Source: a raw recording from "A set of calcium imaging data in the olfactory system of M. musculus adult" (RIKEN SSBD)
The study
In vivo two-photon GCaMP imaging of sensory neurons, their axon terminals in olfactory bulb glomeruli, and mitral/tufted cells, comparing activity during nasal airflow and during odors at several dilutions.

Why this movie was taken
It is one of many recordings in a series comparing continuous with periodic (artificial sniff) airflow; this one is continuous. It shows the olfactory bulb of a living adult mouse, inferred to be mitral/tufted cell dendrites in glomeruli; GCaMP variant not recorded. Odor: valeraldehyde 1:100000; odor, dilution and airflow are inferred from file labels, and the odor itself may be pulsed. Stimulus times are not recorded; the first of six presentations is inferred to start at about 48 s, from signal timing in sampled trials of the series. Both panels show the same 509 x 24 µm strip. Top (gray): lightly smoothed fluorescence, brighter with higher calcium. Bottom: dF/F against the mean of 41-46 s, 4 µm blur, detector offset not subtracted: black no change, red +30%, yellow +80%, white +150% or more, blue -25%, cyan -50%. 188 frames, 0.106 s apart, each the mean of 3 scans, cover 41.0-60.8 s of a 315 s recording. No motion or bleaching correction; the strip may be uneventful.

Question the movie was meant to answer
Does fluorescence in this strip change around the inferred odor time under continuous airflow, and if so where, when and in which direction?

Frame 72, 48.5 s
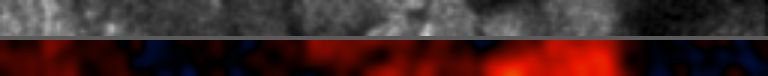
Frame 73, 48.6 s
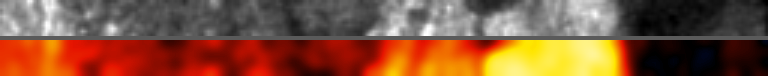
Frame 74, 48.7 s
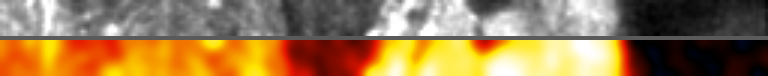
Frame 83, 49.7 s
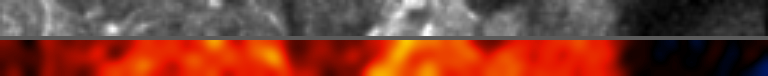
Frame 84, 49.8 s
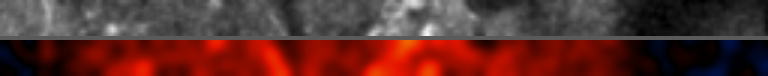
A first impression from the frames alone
Two odor-evoked calcium waves about 0.6 s apart despite inferred steady airflow. Frames: the responding glomeruli peak at 48.7-48.8 s, fall to about half or less at 49.1-49.2 s, and peak again at 49.4-49.5 s. No 0.6 s rhythm is seen before the odor. Knowledge: continuous flow removes the usual sniff pacing. Inference: the rhythm appears only when odor and strong excitation are present. It could come from a pulsed odor valve, recurrent inhibition by periglomerular and granule cells, or external tufted bursting entrained across glomeruli. If it is generated by the circuit, the bulb would be making a sniff-like period without sniffs.

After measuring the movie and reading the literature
Two smell responses probably follow pulsed odor
In a mouse given steady nasal airflow, odor-responsive parts of the brain's smell center lit up twice about 0.6 s apart; the likeliest but untested cause is that the odor itself arrived in two puffs, since a matching recording with artificial sniffs shows two similar waves.

Olfactory bulb glomeruli normally receive input in packets set by breathing. Here the nasal airflow is labeled continuous, yet the odor evoked two waves. Did the bulb make that rhythm, or did the stimulus? The tests that would decide (odor and flow traces, sensory terminals, the other five presentations) cannot be run on these files.

What is seen: 36 of 40 responding bins show two waves; the four exceptions lie in the dim gap. This is one presentation in one movie, and neighboring bins are not independent. Four regions peak at 48.75-48.84 s, fall to 14-51% of that peak, and peak again at 49.35-49.46 s. Before the odor, no 0.6 s rhythm of stable phase appears, although the same measure finds a strong one in the periodic-airflow movie; a weak ripple is not excluded.

Processing did not make the waves. Averaging three scans into 0.106 s frames limits timing but cannot create a 0.6 s trough. Baseline normalization changes scale, not shape. Clipping flattens peaks in the brightest tissue. Shifts are below 0.1 um, no frames repeat, and the dim neighbor does not follow. The excerpt does restrict the claim to the first presentation.

The periodic movie also gives two waves, in 36 of 36 responding bins, with similar duration (median 0.99 s against 1.03 s). I infer at about 72% that odor came in two puffs at the rig's 0.6 s period while airflow stayed steady, which would be a natural control for separating airflow sensing from smell. The record itself says the odor may be pulsed.

Several measurements weaken this. The steepest-rise interval is longer under continuous flow in about 92% of shared bins, by a median 0.056 s, below one frame. The glomerular order from wave to wave held in one analysis (0.66) but not in another (0.30, no better than shifted bins). Estimated input between waves depends on the assumed decay and need not be zero. Decline is faster after the second wave. Inhibition with rebound, or a weak flow ripple, therefore remains possible at about 10% each.

The nearest paper I opened shows mitral and tufted cells coupling to 2 Hz odor pulses in 29 of 70 cell-odor pairs (PMC9145232); glomerular output also follows plumes (PMC8127944). What remains new is at most an example under steady flow. The probable source, Iwata and colleagues 2017, was not openly available and may plot this. The first reader saw the pixels correctly and listed a pulsed valve among the causes; a bulb-made sniff-like period is neither supported nor excluded.

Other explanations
(a) Circuit rebound (recurrent inhibition or external tufted bursting) during one sustained odor pulse: about 10%. For: no clear 0.6 s baseline rhythm, an undershoot, interval slightly longer than in the periodic movie, input perhaps not zero between waves. Against: coincidence with the rig's period, wave count and duration. Not tested; the rat finding of no slow LFP rhythm under continuous flow (PMC3027679) was without odor and does not test it. (b) Residual 0.6 s airflow ripple gating one long odor pulse: about 10%. For: same period; near-threshold 1.67 Hz in L and S. Against: no stable phase, amplitude about 5-20% of the periodic movie. (c) Odor turbulence or valve transients giving two peaks without a designed second pulse: about 4%; no trace to test. (d) The animal's own breathing: about 2%; no baseline rhythm supports it. (e) Motion, focus, clipping, averaging or splicing: about 2%; in-plane shift 0.07 um or less, no duplicate frames, dim neighbor unaffected. Clipping reaches 42% of pixels in the brightest bin, which can flatten peaks but not make a trough.

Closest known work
Nearest: PMC9145232 (opened, passages): mouse M/T cells couple to odor pulsed at 2 and 20 Hz (29 of 70 cell-odor pairs at 2 Hz). Same: bulb output following odor pulses near this rate. Differs: electrophysiology in breathing mice with measured odor; here glomerular calcium under inferred steady flow and unmeasured odor. What is left as new: at most an example under steady airflow, if the inference holds. PMC3027679 (opened, passages): continuous nasal flow without odor, no slow LFP rhythm in rats; same flat baseline, but rat, LFP, no odor pulses. PMC8127944 (opened, passages): M/T glomerular calcium follows plume concentration; awake, natural plumes. PMC6597857 (opened, passages): artificial inhalation imaging; the passages read do not address two waves under steady flow. PMC12506969 and PMC13116878 (opened, passages): cite the likely source. Hayar 2004 (not opened, bibliography title only): external tufted cells intrinsically burst at theta frequency.

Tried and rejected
Latency-order repetition as evidence for a common outside pulse: looked good at first but failed a change of bin selection and a spatial-shift null in the continuous movie, so it is withdrawn as support. Near-zero input between waves: depends on the assumed decay time (0.1-0.3 s tried); withdrawn; my first draft also understated C. Log-decay comparison: undecided. Automatic first-peak intervals for the periodic R, L and gap in a check caught the previous no-odor sniff; re-measured in a check. Motion, duplicates and clipping: not the cause. Ten literature searches did not find the source paper.

